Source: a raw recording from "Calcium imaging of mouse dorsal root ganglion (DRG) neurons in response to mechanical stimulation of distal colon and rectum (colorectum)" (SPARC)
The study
The authors keep the colorectum, spinal nerves and DRGs connected ex vivo in warm Krebs solution, stimulate the colorectum mechanically and chemically, and record which DRG neurons respond and where they lie.

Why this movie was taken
It is one of many recordings across ganglia (T12 to S1), mice and stimuli, made to characterise colorectal sensory neurons. It shows the L6 DRG of a female mouse, 15.5 weeks, saline group. VGLUT2 sensory neurons express GCaMP6f (brighter when calcium rises). The stimulus, inferred from the file name, is probably graded distension (15 to 60 mmHg); onset times are not recorded. Only a small share of a ganglion's neurons serve the colon. Top: widefield fluorescence, reduced in size. Bottom: same field, aligned, showing each spot's rise over its baseline relative to its surroundings (black none, white 6%), lightly smoothed in space and time; it hides field-wide changes, and movement, focus shifts or debris can also light it up. 175 frames, about 0 to 35 s (timing from this mouse's other recordings); one frame in 12 kept, so brief events may be missed. Scale unknown. Not selected for content; may be uneventful.

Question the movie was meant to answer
Do any neurons in this ganglion change their calcium signal during the recording, and if so, which, when and for how long?

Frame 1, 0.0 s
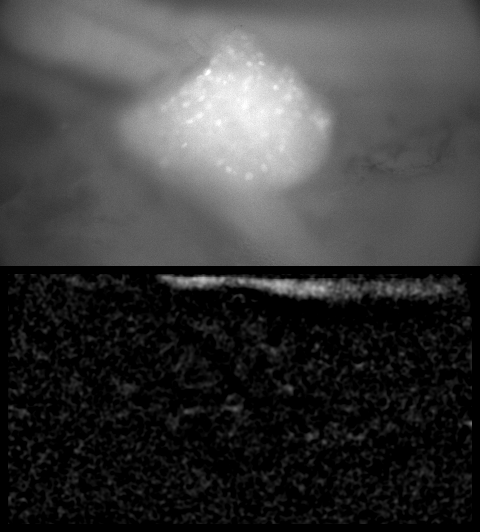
The L6 ganglion houses the cell bodies of sensory neurons whose single axon splits, one branch running out to the periphery and the other into the spinal cord. In colorectal afferents, stretch of the gut wall opens mechanosensitive channels in the endings. Spikes then travel up the nerve and can invade the soma, where voltage-gated channels admit calcium and GCaMP6f brightens. In mouse DRG somata studied this way, one spike usually adds more than 3% and the signal returns to baseline within 1-2 s, so repeated spikes sum (PMC6513768). That work stepped the colorectum to 15, 30, 45 and 60 mmHg for 5 s each. Such a series, if it is the stimulus here, would ask which few somata receive colorectal input and at what pressure each starts to fire.

At the start, the ganglion looks quiescent. Dozens of VGLUT2 somata stand out over a glow probably contributed by deeper, out-of-focus neurons, and pale bands that are probably nerve or root leave its lower side. Bright somata are not necessarily active, since indicator expression and resting calcium also set brightness. No soma shows a clear rise over baseline. The faint arcs curve around spaces about twice as wide as a soma, so they are probably dust on the optics. The strong band lies beyond the ganglion, along the field's edge, so it probably reflects tissue position rather than neuronal calcium.

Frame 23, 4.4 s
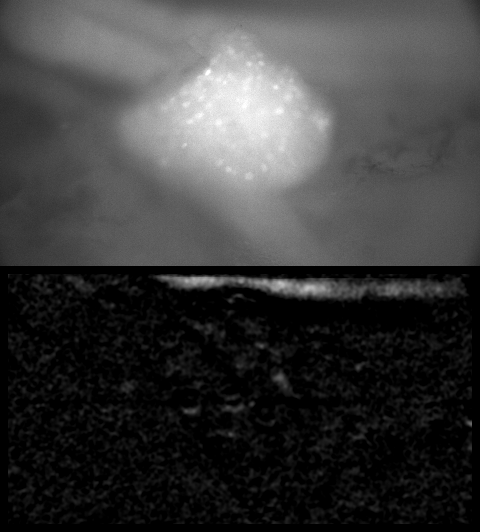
The ganglion still shows no widespread response, but one soma on the flank facing the dark strands outside it probably takes up a little calcium. Its signal, absent at the start, rises by 3-4% between about 1.4 and 2.0 s over a visible bright soma, weakens by 3.6 s without disappearing, and recovers by 4.4 s. A rise of that size and speed would fit one or a few spikes, with later ones topping up the calcium before it is fully cleared. A neighbour just beyond it carries a fainter signal that was already present at the start and also comes and goes.

Movement explains this poorly so far. The ganglion stays in place throughout these seconds, the somata near its tip do not sharpen measurably, and the band beyond it is steady. The thin arcs elsewhere also stay put and are too wide for somata, so they are probably dust rather than cells. With nothing in the preparation visibly disturbed, this looks more like spontaneous activity than an answer to distension. Confidence is modest, because the change is small and sits on a bright cell, where noise is largest.

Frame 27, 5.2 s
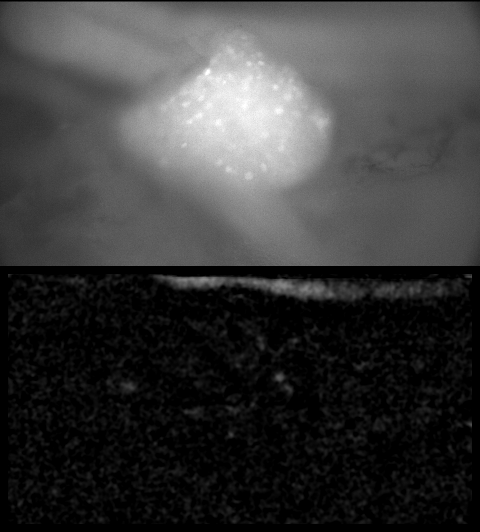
The ganglion still shows no broad response, and the candidate soma on the flank facing the dark strands keeps its weak signal throughout these 0.8 s. The signal's elongated patch narrows to a compact spot over a visible soma, with a fainter tail beside it. If this is calcium, these 0.8 s cannot separate continued spiking from the slow tail of one burst, because DRG somata need 1-2 s to return to baseline with this indicator (PMC6513768). No new rise marks an onset.

The preparation itself now begins to move. After 5 s of rest, the ganglion starts to shift at 5.2 s, and the arcs inside it weaken together. That is what dust fixed in the optics would do once the tissue slides beneath it, so the arcs say nothing about cells. A pull on the attached nerve as the colorectum fills could start such a shift, but no pressure is recorded. The candidate outlasts the first movement and began well before it, so movement did not create it, and neither can it be a response to whatever is starting now. A faint patch at the ganglion's opposite corner was present from early on and shows no onset.

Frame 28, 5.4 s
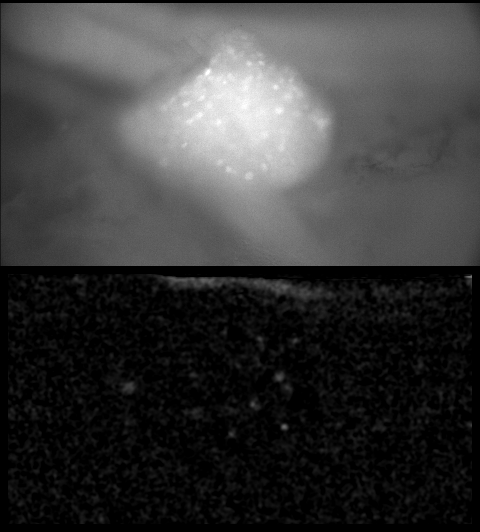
The first distension step may just have begun, because the ganglion is pulled about a third of a soma's width in the 0.2-0.4 s up to 5.4 s, after more than 5 s without moving. The nerve still joins it to the colorectum, so filling of the gut could tug it this way, though no pressure record confirms it.

In the same 0.2 s, a compact, soma-sized rise of 3-4% appears deep in the rounded lower flank, in line with the established candidate, and a weaker, less regular one strengthens nearer the centre. If the lower one is calcium, a spike or two probably reached the soma and opened its voltage-gated channels, since one spike usually gives more than 3% in these cells (PMC6513768). It was at noise level before. No equally distinct bright soma lies there in widefield, so a deeper or dimly labelled neuron is possible.

The earlier candidate persists, slightly weaker, with no fresh rise. A response to the start of stretch and an artefact of the shift itself would both begin at this instant, so timing alone cannot decide. A brief rise that decays while the tissue then stays still would favour calcium.

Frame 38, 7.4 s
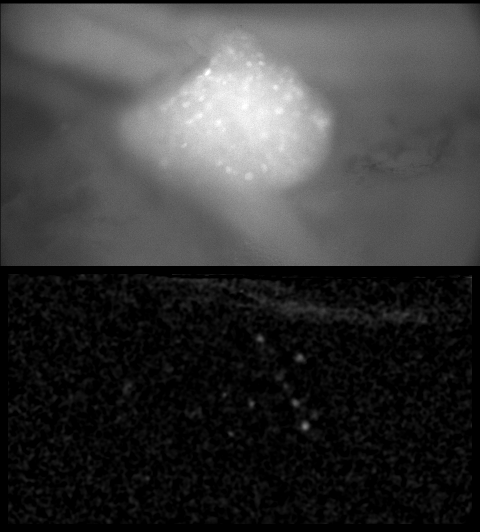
The ganglion is now held in its new position, as it would be during a maintained distension, and several sites rise while it stays there. The lower site decays to near noise by about 6.6 s, about a second after its peak. Since the tissue has already stopped moving, that pace fits clearance after one or two spikes and makes it a possible onset response.

Two somata on the flank facing the dark strands rise from about 5.6 s, one high on the flank and one lower. The lower of the two reaches about 5% within half a second of the shift and then stays flat, which a low-threshold stretch afferent or a simply displaced cell could equally do. A third soma, in the rounded lower flank beside the lower site, behaves differently: it climbs steadily from 6.0 s to 7.4 s in motionless tissue, as expected if successive spikes add calcium faster than it is cleared. The central site peaks around 6-7 s and weakens.

The original candidate sinks until about 6.8 s and is barely recovering at 7.4 s. Each spot stays put, so nothing travels between cells. The different courses argue against one slow focus drift as the cause of all of them.

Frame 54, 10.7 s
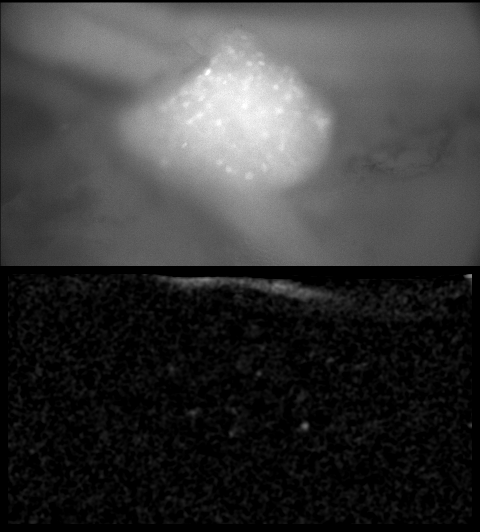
The first hold probably ends here: from about 10.1 s to 10.9 s the ganglion slides partly back, about 5 s after it was first displaced. That matches the 5 s pressure steps used in this preparation in earlier work (PMC6513768), so a distension step and its release are the likely cause, although pressure is not recorded.

The soma in the rounded lower flank keeps adding calcium until about 8.9 s, peaks near 5%, and is already declining before the release, at roughly three quarters of its peak by 10.1 s and lower at 10.7 s. A rise over 3 s followed by a sag during the hold would fit an afferent whose firing adapts. No distinct bright soma lies there in widefield, so the neuron may be deep or weakly labelled.

The sites nearer the flank facing the dark strands last until about 10.1 s and then fall within about a second as the ganglion returns. Afferents that stop firing when stretch ends would do this, and so would cells that slip out of position; the flat plateau of the brightest one follows the displacement too closely to choose. A central site strengthens around 8-9 s and fades by 10.1 s in still tissue, perhaps a brief burst.

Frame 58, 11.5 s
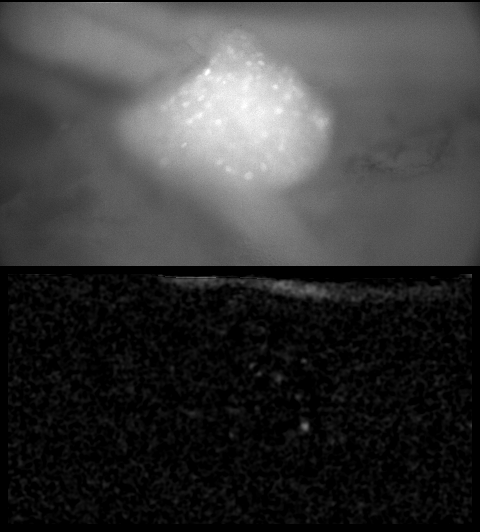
The ganglion rests between shifts, and one soma still carries raised calcium. In the rounded lower flank, the signal that had been sinking stops falling and recovers a little by 11.3 s, now about 5.5 s after it appeared. A single burst should have cleared within 1-2 s, so if this is calcium, some spikes are still arriving. If the gut has been released, as the tissue's return suggests, that firing is outlasting the stretch, either as afterdischarge or because it was never driven by the colorectum. The smooth glow at this site argues against a false rise from a sharp cell edge, but a deeper cell brought into focus cannot be excluded.

From 11.1 s, weaker rises appear at the original candidate soma and along the upper flank facing the dark strands, and some strengthen by 11.5 s. The ganglion itself hardly moves in these 0.8 s, so continued movement is not a good explanation; low-rate spontaneous spiking is possible, but the signals are close to noise. The flat soma low on that flank, which had held about 5% while the tissue was displaced, has dropped to about a quarter of that, as either a stretch-driven or a displaced cell would.

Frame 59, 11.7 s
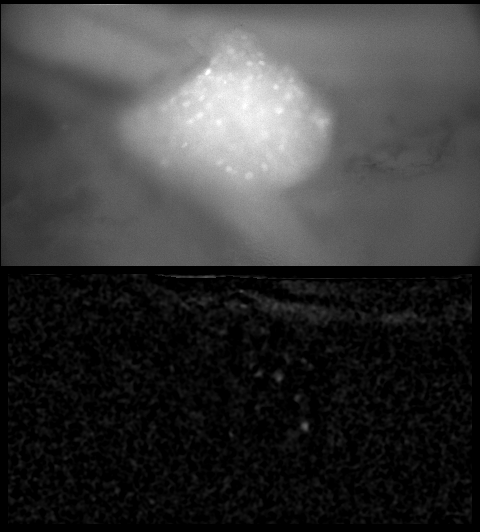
A second distension step probably begins: the ganglion is pulled again in these 0.2 s, in the same direction as at 5.2 s and farther, after about a second at rest. The repeat supports gut filling as the cause, since random drift would hardly return on a schedule.

The soma in the rounded lower flank keeps its signal through the pull, slightly dimmer but with no clear decay, about 5.7 s after it appeared. After alignment, the spot still sits at the same place in the ganglion, so it belongs to the tissue rather than to something fixed in the optics. That fits a neuron whose continuing spikes keep its calcium raised, although a lasting focus change remains possible.

The signal nearer the centre is the original candidate soma on the flank, weakly raised again and a little more compact. It overlies a bright cell that brightened before the tissue first moved, so it is probably active on its own schedule. A weaker site between it and the lower soma persists. No new soma clearly joins in within 0.2 s, which is short for a spike-driven rise that must travel from gut to ganglion and accumulate.

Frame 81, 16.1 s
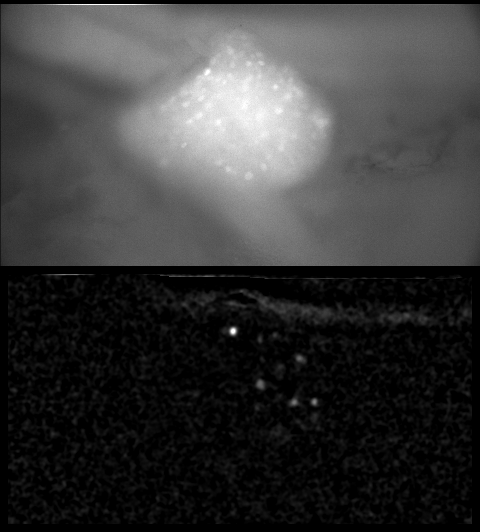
A soma near the ganglion's tip now gives the clearest response so far, probably a sensory neuron recruited by the second, stronger stretch. The ganglion was pulled at 11.7 s and is held; the tip signal starts by 12.1-12.5 s, reaches the 6% display ceiling by 13.9 s and stays there through 16.1 s. A climb of 2 s in motionless tissue is what summed spikes produce. The same cell was silent during the first hold, although that shift started from rest, so displacement alone does not light it. A colorectal afferent that ignores 15 mmHg and answers from 30 mmHg would be classed as high-threshold (PMC6513768).

The outer of two paired sites on the flank facing the dark strands, also silent before, ramps up over about 3 s from 12.5 s, and may be another such afferent. The inner one returns within half a second and stays flat, as in the first hold, so it could be a low-threshold afferent or a displaced cell.

The lower-flank soma fades from about 13 s and is near noise by about 15 s, ending a raised signal of about 8 s. A central soma, distinct from the earlier central site, rises from about 13.5 s and levels off by 14.7 s, without any matching movement.

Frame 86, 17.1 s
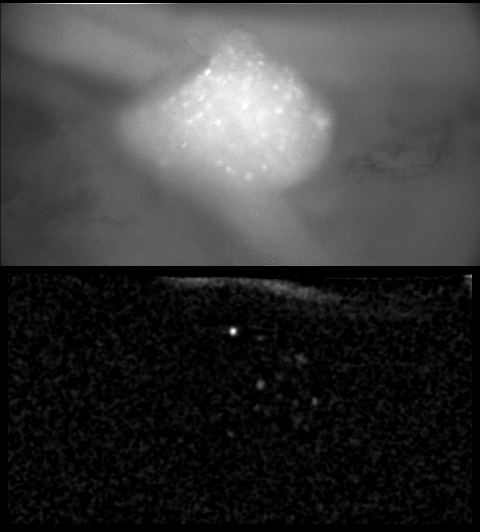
The second distension step probably ends here. The ganglion starts to slide back at about 16.7 s, 5 s after it was pulled, and the raised signals begin to fall just afterwards, as expected of afferents that stop firing when the gut wall is unloaded.

The order of events helps. The tip neuron, up for about 4.6 s, is still near 8% at 16.9 s, when the tissue has already moved most of the way, and only starts to fall at 17.1 s. The outer paired site on the flank facing the dark strands holds about 4% until 16.9 s and is lower by 17.1 s. A cell that merely slipped out of place would dim with the movement, whereas calcium must be cleared after the last spikes, so the lag of about 0.4 s favours calcium at both. The inner paired site drops in nearly the same way, but from a flat plateau that followed the tissue each time, and it is nearing its resting level by 17.1 s.

The upper-flank site becomes diffuse. The central soma hardly changes, so this is not a general loss of focus, and its firing, if that is what it is, does not follow the stretch.

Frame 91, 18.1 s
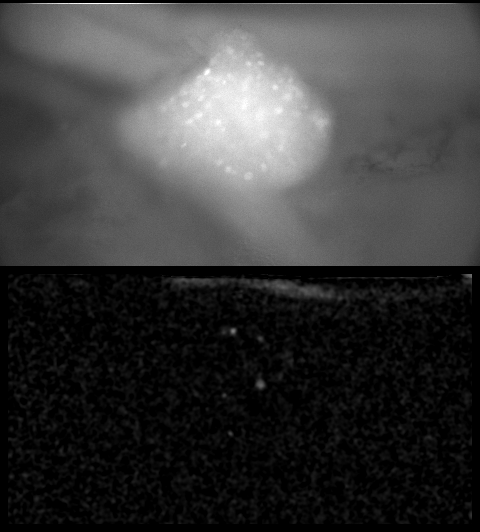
The neuron near the ganglion's tip is clearing its calcium after the stretch was probably released. Its signal falls smoothly from about 7% at 17.1 s to about 3% by 18.1 s, without moving. A fall over about a second matches the 1-2 s that GCaMP6f takes to return to baseline in DRG somata (PMC6513768), so firing has probably stopped or become sparse rather than merely slowed. The remaining 3% is what one late spike, or the end of the decay, would leave. Its elevation has lasted about 5.6 s and ends with the hold.

The outer paired site on the flank facing the dark strands falls over the same second, from about 3% to under 1% by 17.7 s, and the inner one settles at its low resting level. Shared timing now has a simple explanation: the ganglion has slid back toward rest, as it would when the gut empties. The upper-flank site breaks up and fades.

The central soma holds its signal steady, so the tissue has not simply gone out of focus, and this cell is probably not driven by the same stretch. Faint spots beside the tip soma at 18.1 s are too weak to count as new firing.

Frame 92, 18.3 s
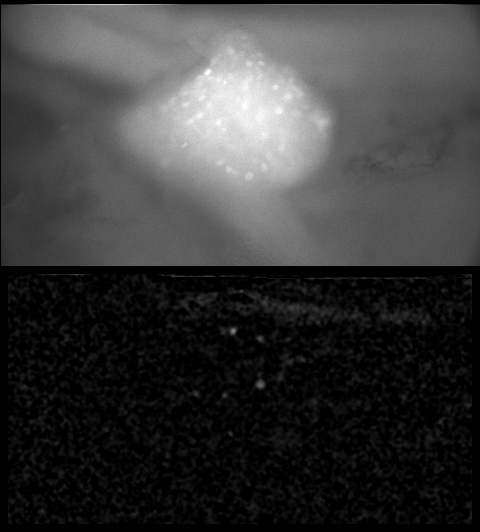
A third distension step probably begins, because the ganglion is pulled again in the 0.2 s up to 18.3 s, 6.6 s after the last pull and in the same direction. The regular spacing, after pulls at 5.2 and 11.7 s, makes a programmed stimulus far likelier than chance drift.

The neuron near the ganglion's tip stops losing calcium at this moment: its signal holds at about 3% or turns up slightly instead of falling further. New spikes from the gut could be starting to offset clearance, but 0.2 s is too short, and the smoothing too strong, to tell this from the tail of the decay. The central soma is essentially unchanged, as it was through the release.

Both signals stay round and fixed while the tissue moves, so neither is created by the pull. Faint, irregular patches appear at the same moment on the flank facing the dark strands and on the opposite side, where displaced cell edges and the first calcium of recruited afferents cannot yet be separated. The weak spot beside the tip soma remains near noise. No soma shows a convincing new onset yet.

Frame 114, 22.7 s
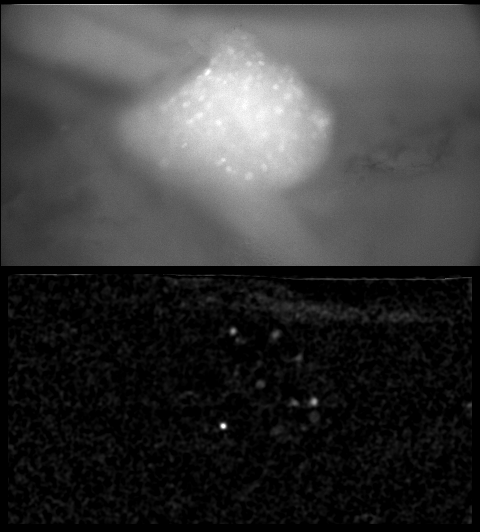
The third hold brings the tip neuron back, and a new signal starts independently. The tip soma climbs from about 3% to 7% by 18.9 s, within about 0.7 s of the pull, then sinks in motionless tissue to about 2% by 21.9 s and jumps to 5% at 22.3 s. A second recruitment after the stretch, followed by sagging and a fresh burst, fits a stretch afferent whose firing adapts during the hold.

The outer paired site on the flank facing the dark strands ramps up over about 3 s to about 5%, above its previous hold, as an afferent coding stronger stretch might. A site high on that flank nearer the tip rises too. The inner paired site returns to its usual flat level.

Another signal grows in the row of somata along the lower margin, near the exiting pale band. It is weak until about 20 s and is still climbing at 22.7 s, at about 8%. It starts more than a second after the pull and no other soma in its row joins, so movement explains it poorly. It is narrower than the other somata and sits beside the centre of the soma beneath. A small neuron taking up calcium could do this; so could a bright particle settling there.

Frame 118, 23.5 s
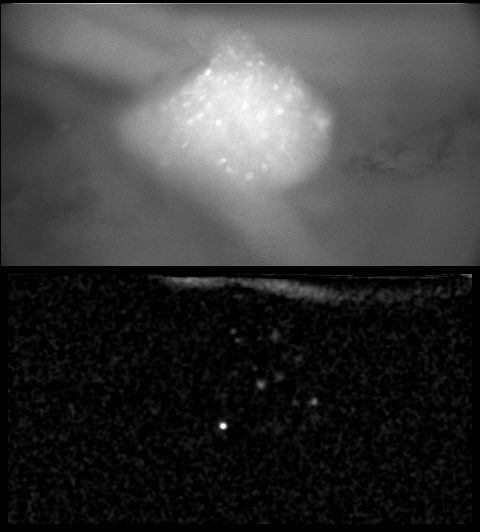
The third distension step probably ends, as the ganglion starts to slide back at about 23.2 s, 5 s after it was pulled. The lower-margin signal ignores this. It is still climbing, from about 9% to nearly 10% at 23.5 s, although the display ceiling makes it look merely steady and slightly wider. A colorectal stretch afferent should lose drive when the gut is unloaded, so if this is a neuron, it is probably firing for another reason or filling with calcium it cannot clear; a settled bright particle would also look like this.

The tip neuron fades from about 3.4% at 22.9 s to 2% at 23.5 s. Its decline began before the tissue moved, so clearance after the burst at 22.3 s explains it better than movement. The outer paired site on the flank facing the dark strands holds about 5% until the release and then drops, as it did at the end of the previous hold, and the inner one and the site nearer the tip on the upper flank weaken with it.

The central soma brightens slightly and a faint patch returns at the original candidate soma beside it. Neither change is large enough to show recruitment.

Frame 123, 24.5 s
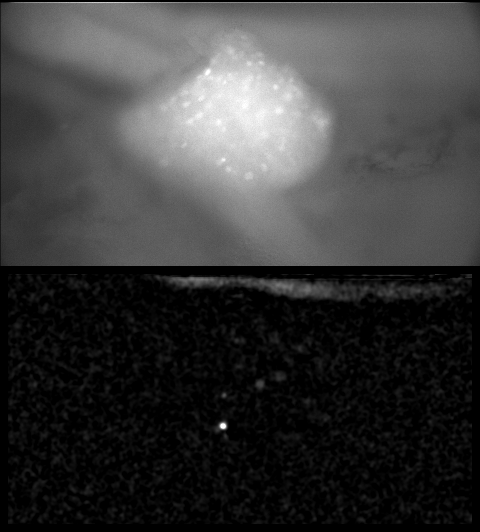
The gut is probably at rest between steps, and the stretch-linked signals clear while the lower-margin one does not. The outer paired site on the flank facing the dark strands falls from about 4% at 23.5 s to under 1% by 24.5 s, a pace that fits calcium clearance once spikes stop. The tip neuron sinks to about 1%, its lowest level since it was first recruited, and shows no renewed burst. The site nearer the tip on the upper flank drops as well. Most of the tissue's return is over early in this interval, so focus drift alone explains these smooth declines less well than the end of stretch-driven firing.

The lower-margin signal instead creeps up to about 11% by 24.5 s, more than 4 s after it appeared. Calcium in DRG somata should fall within 1-2 s of the last spike (PMC6513768), so a neuron here would have to keep firing through the pause. That makes a colorectal stretch afferent less likely and leaves spontaneous firing, an overloaded cell or a bright particle.

A small, weak spot emerges by 24.1 s between the lower-margin site and the centre. It lies near rather than over a visible soma, so it cannot be called a new neuron.

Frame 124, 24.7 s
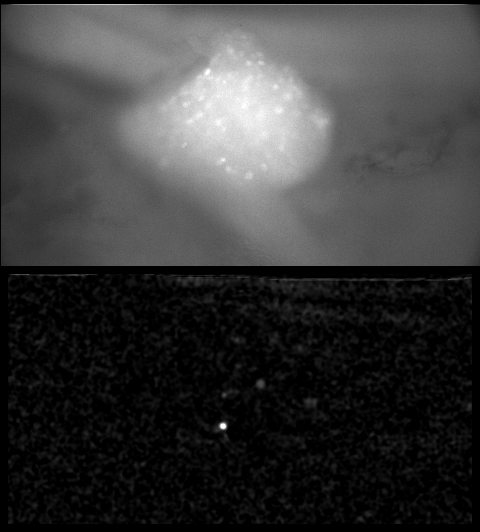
A fourth distension step probably begins: the ganglion is pulled once more within 0.2 s, 6.4 s after the third pull and farther than before. Four pulls at even spacing, each displacing the ganglion at least as far as the last, are what a 15, 30, 45 and 60 mmHg series would do to a ganglion still tied to the gut.

The lower-margin signal stays round, fixed and unchanged at about 11%. That shows it belongs to the tissue and is not created by displacement, but it also shows no sign of answering the stretch. The central soma holds its weaker signal, essentially unchanged.

The faint patch over the original candidate soma drops toward noise, faster than GCaMP6f would be expected to clear, so displacement probably contributes there. A blocky patch appears at the paired sites on the flank facing the dark strands, where signals have risen after each of the last two pulls. It may be the start of another recruitment, though the first 0.2 s cannot exclude displaced edges. The tip neuron has not yet risen. The weak spot between the lower-margin site and the centre persists with a sideways tail and stays uncertain.

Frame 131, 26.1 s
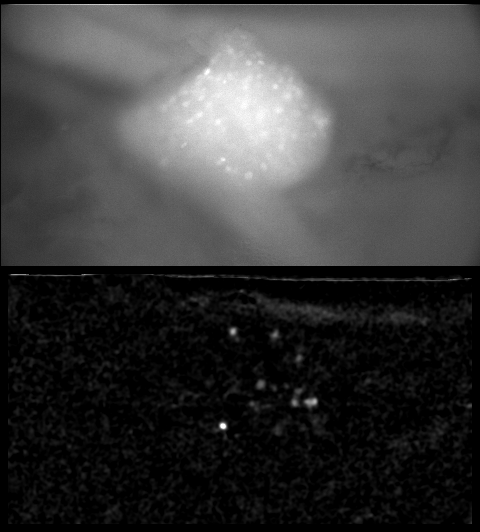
Several afferents are probably recruited together by the strongest stretch. The ganglion, pulled at 24.7 s, has reached its new position by about 25 s, and the signals keep growing after that. The tip neuron jumps by about 3% in the 0.2 s before 25.1 s, the step expected of a spike or two, and climbs to about 7% by 26 s. The outer paired site on the flank facing the dark strands ramps smoothly past 5%, and a neighbour just inside it, nearly silent in the second hold and only faint in the third, rises to about 4%, so the outer spot now looks double. That adjacent cell may have a still higher threshold. The site nearer the tip on the upper flank also reaches its highest level yet, close to 4%.

Displacement could help brighten these cells, since it too is greatest now, but gradual growth in still tissue and a tip neuron that jumps separately fit firing better. The inner paired site returns to its usual flat level, so it gives no evidence of coding pressure.

The lower-margin signal stays at about 10-11%, about 5.6 s after it appeared, neither boosted by this stretch nor weakened by the pause. The central soma barely changes.

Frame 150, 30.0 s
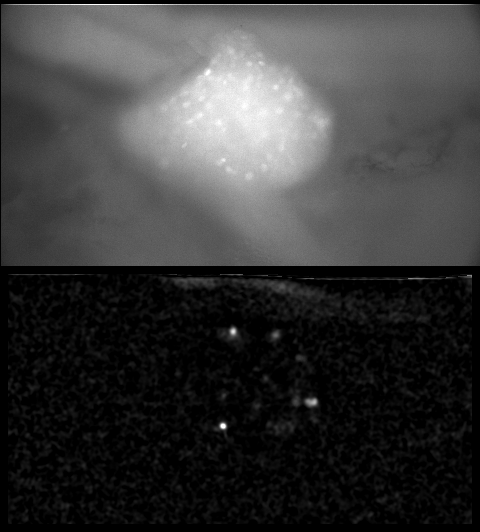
The fourth hold is sustained until about 29.8 s, when the ganglion begins to slide back, 5 s after the pull. During it, the outer paired site on the flank facing the dark strands grows to about 7% by 28.6-29.0 s, its highest level, and its inner neighbour stays near 4%. Afferents that fire faster or longer at higher pressure would produce this. The tip neuron is recruited again but irregularly, swinging between about 3.5 and 7%, as expected if spikes arrive in bursts and calcium partly clears between them.

The central soma fades from about 27 s and is near noise by about 28.5 s while the ganglion is held still and other sites persist. That local, gradual loss fits clearance after firing stops. Since it also ignored the pauses and pulls since about 14 s, it is more likely spontaneously active, or slowly refocused, than driven by the gut.

The lower-margin signal stays near 10% through 30.0 s, about 9.5 s after it appeared, with no more fluctuation than the baseline noise allows for such a bright spot. A neuron firing discrete spikes would be expected to vary more unless its indicator is saturated. At 30.0 s the tip signal is rising again, with a faint halo that movement may contribute.

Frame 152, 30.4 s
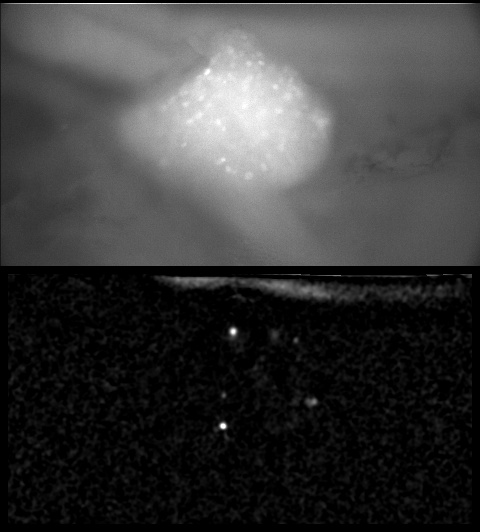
The fourth stretch is probably being released, and the cells part company. In these 0.4 s the tip neuron brightens from about 6 to 7.6%, although the ganglion is sliding back and its neighbours are fading. Its halo fades while the soma fills out, so this is probably a fresh burst of spikes, perhaps a response to unloading or the last of its firing, with calcium entering faster than it is cleared.

The outer paired site on the flank facing the dark strands falls from nearly 6% to 4%, and its inner neighbour and the site nearer the tip on the upper flank dim with it. These are the sites that grew during the holds, so several afferents stopping together when the gut empties explains the shared loss at least as well as movement. The inner paired site also drops, as it has with every return. A faint spot beside the upper-flank site appears with the tissue shift and is too weak to count as recruitment.

The lower-margin signal stays near the display ceiling, about 9.9 s after it appeared. It has now passed through two releases without any decline, which speaks against stretch as its cause.

